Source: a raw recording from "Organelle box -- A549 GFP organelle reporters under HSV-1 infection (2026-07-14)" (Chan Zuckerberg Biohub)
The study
Live human A549 lung adenocarcinoma cells, each well carrying one GFP-tagged organelle marker, are filmed uninfected or infected with mCherry-tagged herpes simplex virus 1 (MOI 3) on a spinning-disk confocal.

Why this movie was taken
It is one uninfected control field (well A2) among many, for comparison with infected wells; it was not chosen for what it shows. Four panels: top left, GFP-tagged EDC4 (listed as a P-body marker), maximum projection that may not span the cells' whole depth; top right, label-free phase, one plane; bottom left, viral mCherry channel, one plane (no virus was added to this well); bottom right, Hoechst (DNA), one plane. The marker name is doubtful: the archive's pattern matches ATG101 (autophagosome formation sites) on other plates, so two lines may have been swapped. Seven frames, 3 h apart, 0 to 18 h after virus was added to the infected wells; 0.351 µm per pixel. Cells can move, divide or detach unseen between frames. Fluorescence is shown with gamma 0.7 and fixed contrast; the brightest parts can saturate. Bleaching, drift and focus are uncorrected.

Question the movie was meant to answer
Without virus, what do the GFP marker's distribution, the cells and their nuclei look like over 18 h, and does anything change?

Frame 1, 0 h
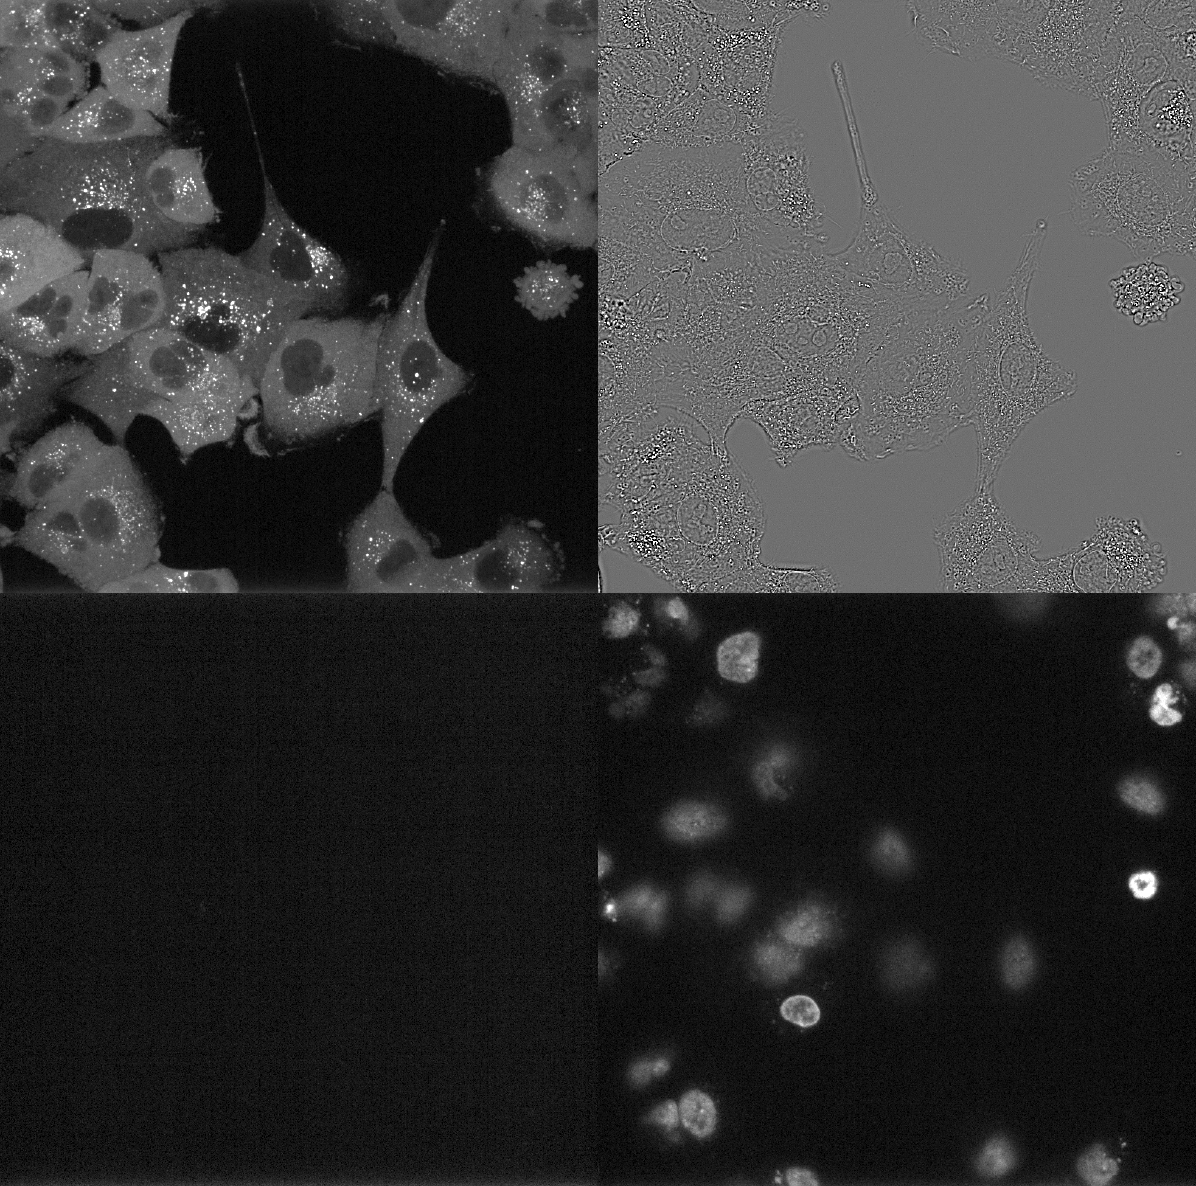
These are A549 lung carcinoma cells without virus, the baseline against which HSV-1-driven changes in organelles and nuclei will be judged. If the GFP label is EDC4, it marks the scaffold of the mRNA-decapping machinery, which exchanges between the cytosol and P-bodies, condensates holding translationally repressed mRNA. If it is ATG101, a ULK1-complex subunit, puncta would mark sites where autophagosomes begin.

At 0 h most cells hold the marker in two pools: a diffuse cytoplasmic pool that leaves nuclei dark, and many puncta, often massed beside the nucleus. Cells differ widely in punctum number and brightness. Such dense juxtanuclear clusters are not the sparse, scattered pattern typical of P-bodies in other cells, but they don't settle the marker's identity; some may be lysosomal or autofluorescent.

Spread cells form patches bordering open substrate, and two extend long, thin processes into it, probably trailing or exploratory protrusions. Several nuclei look lobed, or cells contain more than one, as is common in cancer lines. One isolated cell is rounded and knobbly with compact, ring-like DNA: probably apoptotic blebbing, although a prometaphase chromosome ring is possible. Another cell, at the upper right, has bright, irregular chromatin. The mCherry channel is empty, as expected without virus.

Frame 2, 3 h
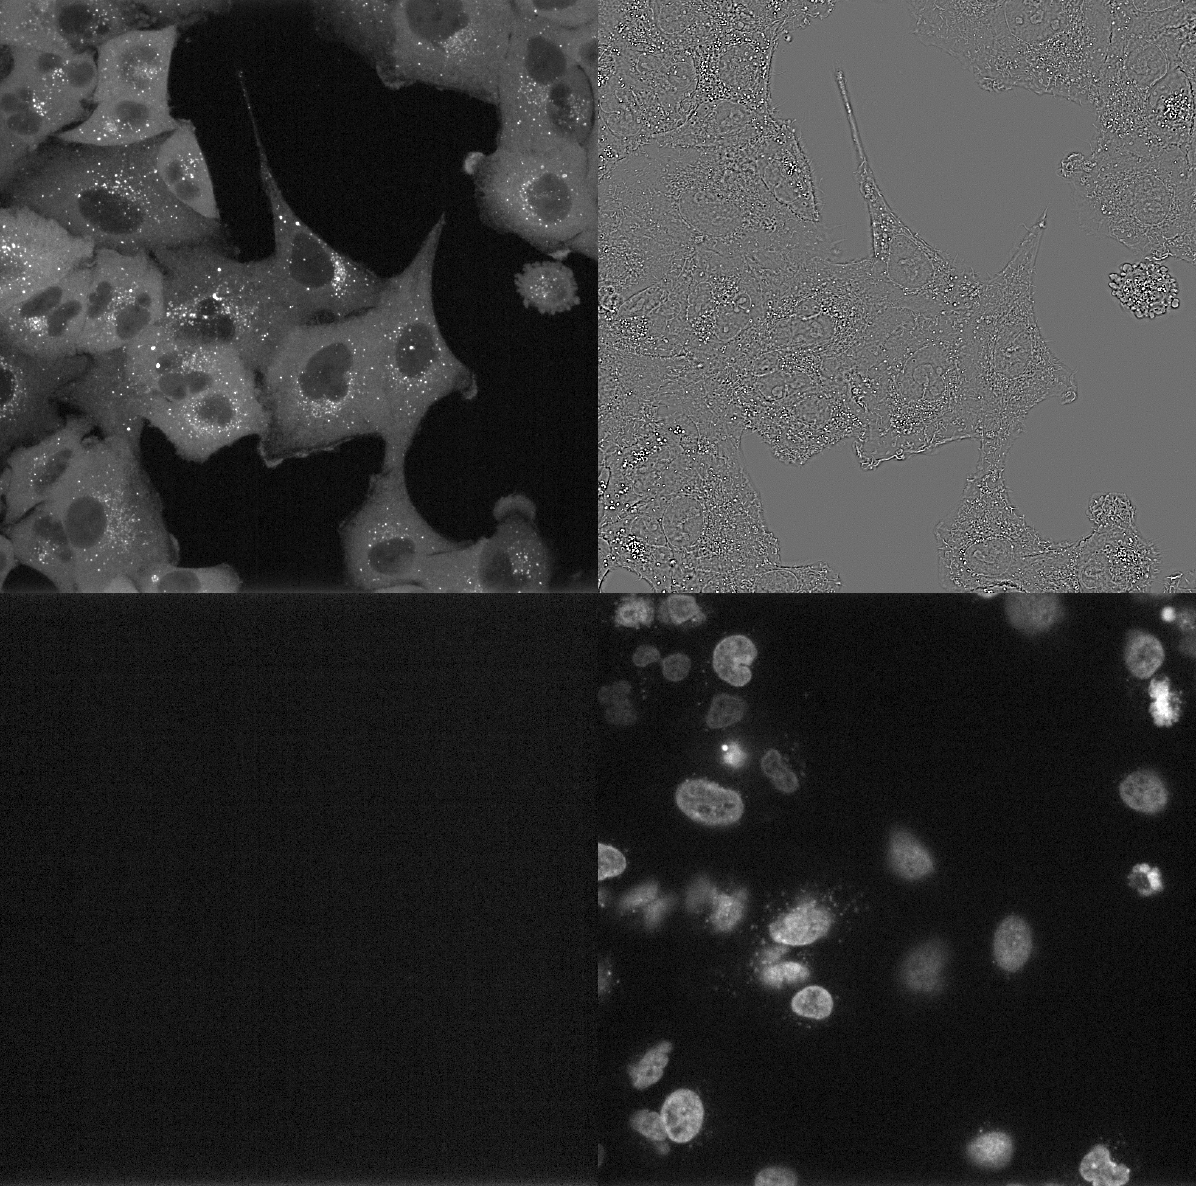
The cells are spreading and tightening contacts, while their brightest marker puncta become less conspicuous. The tapered cell at the right edge of the central patch broadens against its left-hand neighbour until the marker barely shows a boundary between them; overlap or close contact is likelier than fusion. Ruffle-like or rounded protrusions at several free edges suggest active membrane remodelling. The longest process, on the spindle-shaped cell above, persists.

Bright puncta fall from about 25 to 15 per 1000 µm² of cell while the diffuse cytoplasmic pool dims by only about 5%, so uniform bleaching is a poor explanation. P-body dissolution, turnover of autophagosome sites or recovery from handling could do this. The nuclei are also sharper, so a focal shift may contribute, and two uninfected fields in another well show no such drop.

The isolated knobbly cell remains rounded with clumped, ring-like DNA, and has neither divided nor respread. That weakens the prometaphase reading and favours death, although a prolonged mitotic arrest is possible. In the left-hand patch, a clump of condensed DNA with one brilliant speck is now resolved beside the large oval nucleus, probably a dying cell or its remains; 0 h was too blurred to show whether it is new. The mCherry channel remains empty.

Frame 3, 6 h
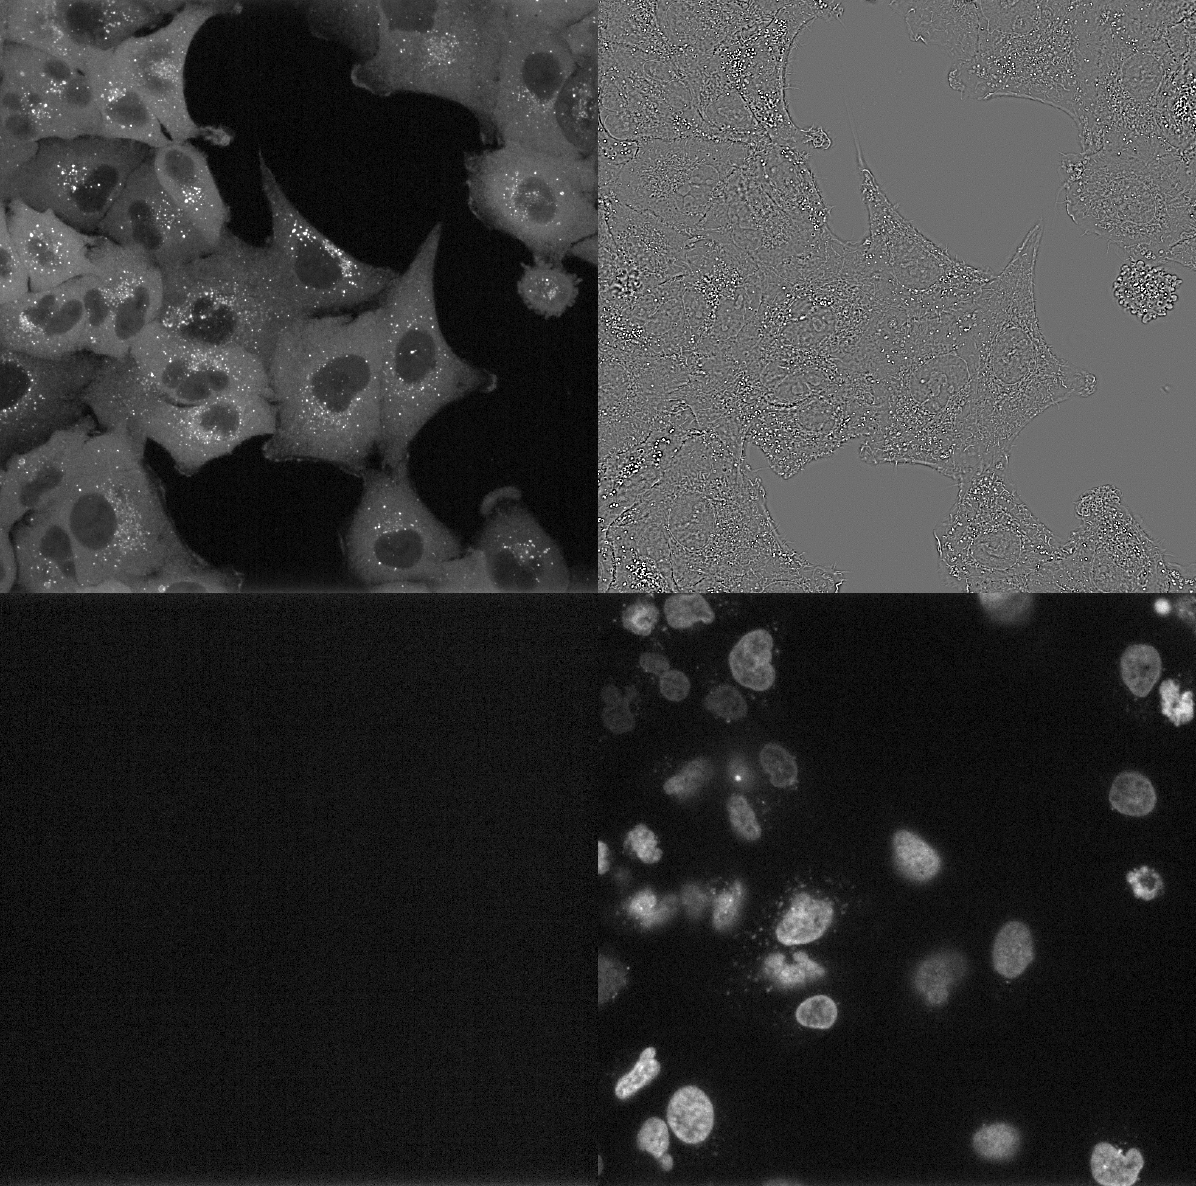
One cell in the left-hand patch has probably divided. Its single large oval nucleus, about 340 µm² at 3 h, is replaced by two clearly smaller nuclei, the upper about 160 µm², in adjoining cells, as expected if mitosis, usually about an hour, fell between frames. Both cells share the mother's low diffuse marker level and meet at a new boundary, which favours sisters, though migration of a neighbour cannot be excluded. Both also carry puncta clustered on one side of the nucleus, roughly 20 to 30 each, coarser in the upper cell. Puncta were therefore either carried through division or rebuilt within three hours.

The spindle-shaped cell has pulled in much of its long process, leaving a thin strand likely to be a retraction fibre, which supports a trailing tail over a growing protrusion. Its puncta, still massed along one side of the nucleus, have regained their 0 h signal. Across the field, however, bright puncta stay as sparse as at 3 h, so that fall has lasted while single cells vary; assembly, transport or focus could explain this.

The knobbly cell still has ring-like chromatin and retains diffuse marker, so it has not obviously lysed. Six hours is far too long for normal prometaphase, leaving slow death or mitotic arrest. The left-hand patch's condensed DNA is now one speck in a blurred haze, probably partly out of focus. The mCherry channel stays empty.

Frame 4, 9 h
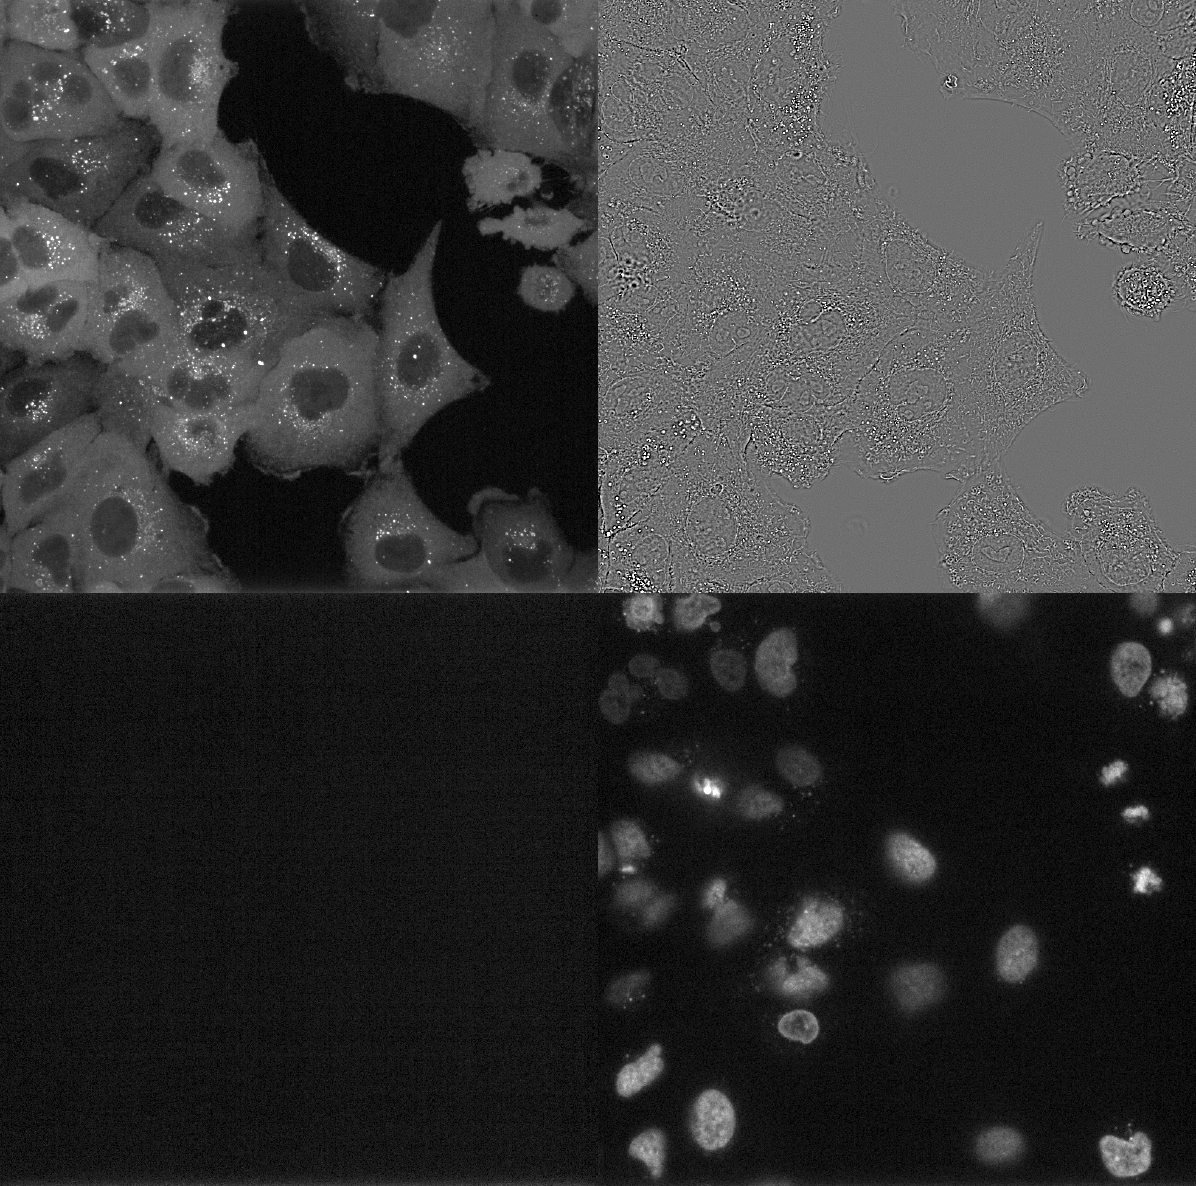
A cell beside the knobbly one has divided. Its single rounded nucleus at 6 h is replaced by two small, compact DNA masses, each in its own ragged-edged cell, as expected in late telophase or early G1. Thin strands of marker crossing the gap beside the daughters are probably retraction fibres left as the mother rounded up.

The mother's perinuclear puncta are mostly gone: about 29 clear puncta before division, but only three or four in each daughter, whose diffuse marker is bright. P-bodies disassemble during mitosis in U2OS cells (PMC3534667), and autophagosome formation is repressed then in other cells (PMC7138195), so this fits either identity; greater cell thickness may also hide puncta.

The knobbly cell's chromatin has collapsed from a ring into a brighter clump while its blebs have gone and its outline has smoothed, leaving death or mitotic arrest open. The condensed DNA in the left-hand patch, a speck at 6 h, is large and bright again, so its apparent size varies with focus or position; it may be a dying cell or remains carried by its neighbours.

That patch has spread into open substrate and met the spindle-shaped cell, whose long process is largely gone. The spindle cell's puncta stay massed beside its nucleus. The mCherry channel remains empty.

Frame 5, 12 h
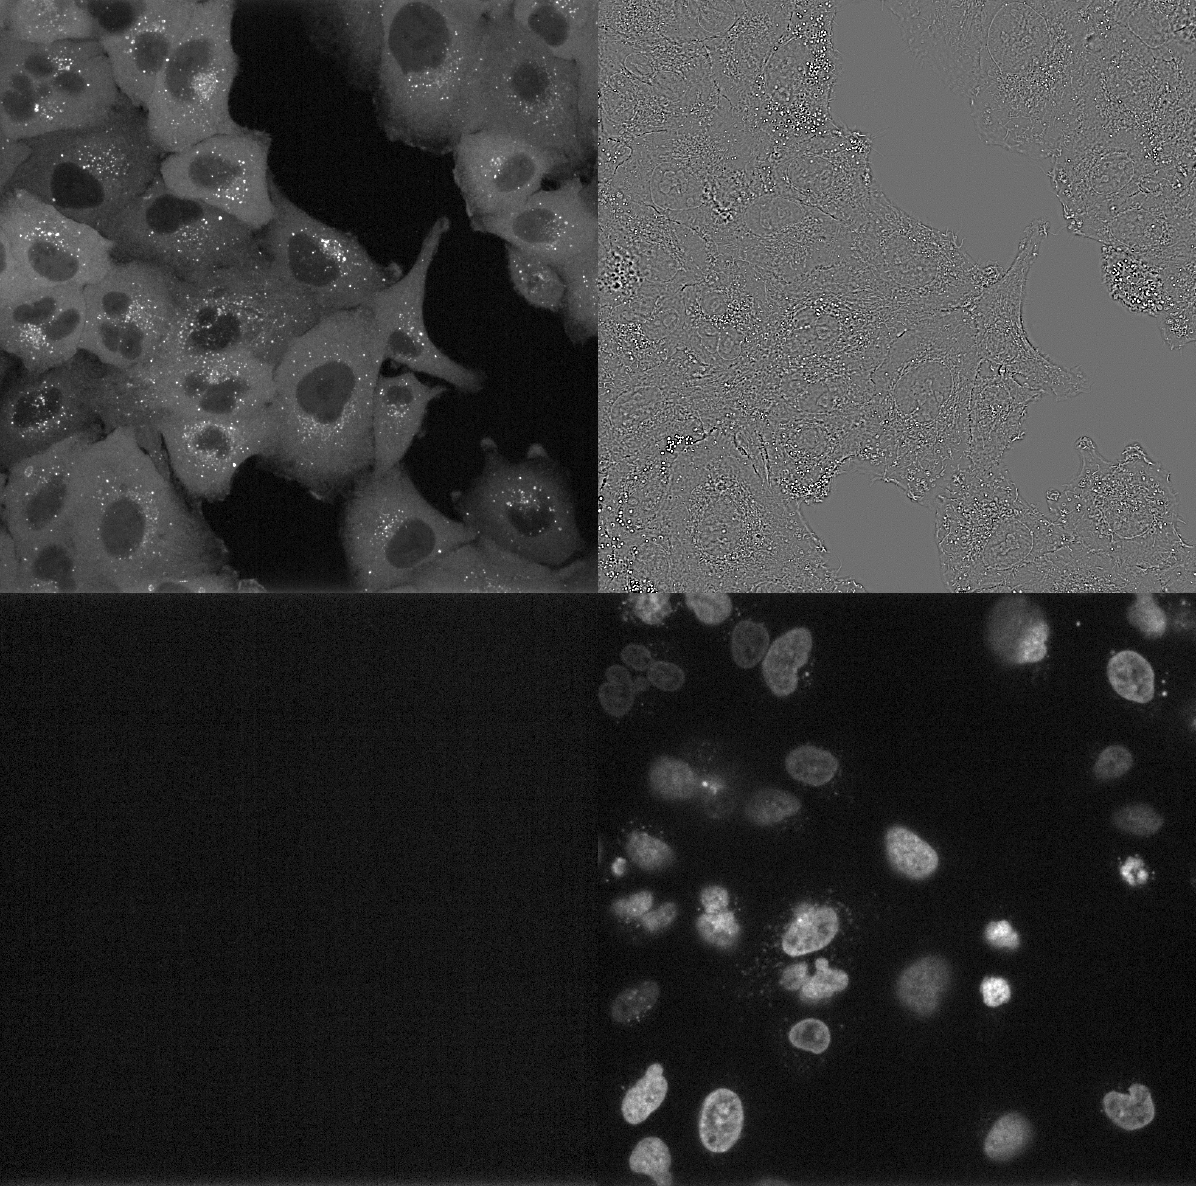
The tapered cell at the right edge of the central patch has divided. Its oval nucleus is replaced by two small, bright nuclei in adjoining cells, as expected shortly after mitosis while chromatin is still compact. The upper daughter's arms follow much of the mother's outline, so it probably respread along retained adhesions or retraction fibres. The mother had about 46 clear puncta; the daughters hold 16 to 18 each, already clustered beside their nuclei, so this pair shows much less loss than the first.

The pair born by 9 h has flattened, their nuclei have enlarged and dimmed as chromatin decondensed, and puncta have returned beside them, 11 and 18 clear ones. Loss around mitosis with recovery in G1 therefore rests mainly on this pair; either EDC4 or ATG101 could show it, and the second pair may simply have been caught later.

The knobbly cell has stopped looking knobbly: it has spread into a teardrop touching its neighbours, while its DNA is again a compact, ring-like clump. Renewed adhesion is unexpected in simple apoptosis and fits a cell leaving a long mitotic arrest, though a dying cell dragged by its neighbours could look alike. The left-hand patch's condensed DNA is down to faint specks, but it faded and returned between 3 and 9 h, so focus is as likely as degradation. mCherry stays empty, so this turnover needs no virus.

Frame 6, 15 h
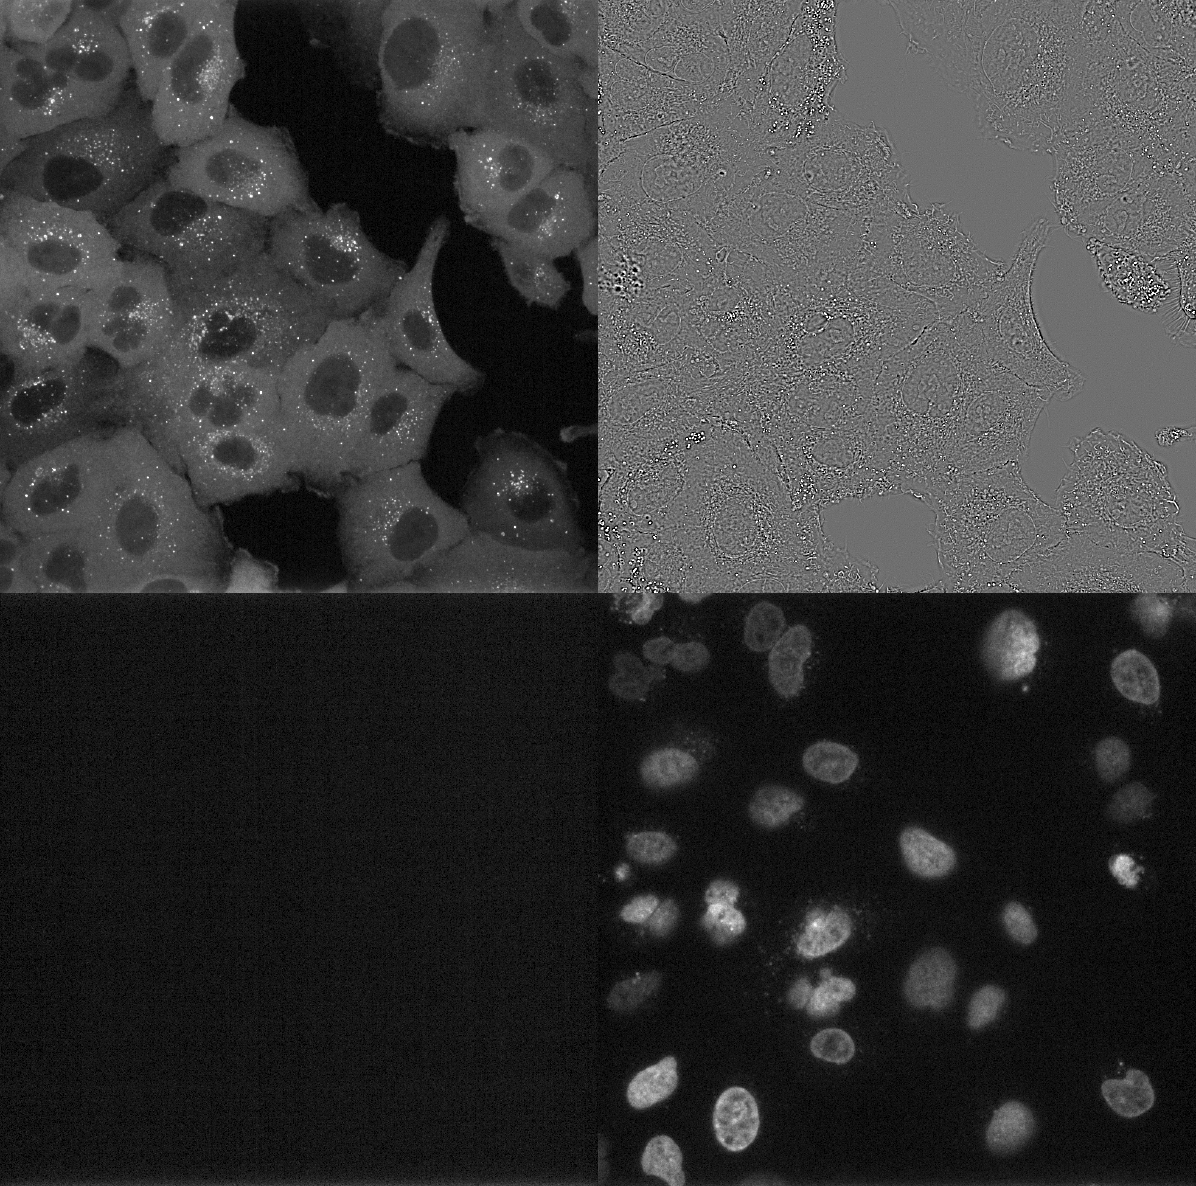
The pair born by 12 h is now passing through early G1. Their nuclei have gone from small, bright and lumpy to larger, smooth, dimmer ovals as chromatin decondensed. The lower daughter has flattened against its large neighbour, and its clear puncta have risen from about 16 to 27, while the upper's have barely changed, about 18 to 21. That lends only weak support to a link between puncta and the cell cycle, and doesn't separate EDC4 from ATG101. The upper daughter's free edge is a smooth concave arc between two tips, as expected if contractile actin pulls between anchored adhesions.

Elsewhere, a cell at the top of the central patch has pushed a broad, ruffled front into open substrate, probably a lamellipodium.

The once-knobbly cell remains spread, its outline a teardrop roughly 35 µm long against about 20 µm across when round. Its DNA is one ragged mass to one side, and the marker is now dimmer over it than around it, which was not so up to 12 h. That could mean a nuclear envelope has re-formed, as in mitotic slippage, though dense chromatin alone can exclude the marker. In other work, drug-arrested A549 cells slipped out of mitosis after about 19 h on average and seldom died in arrest (PMC3006339). The left-hand patch's condensed DNA is out of sight, but focus also shifted there. mCherry stays empty.

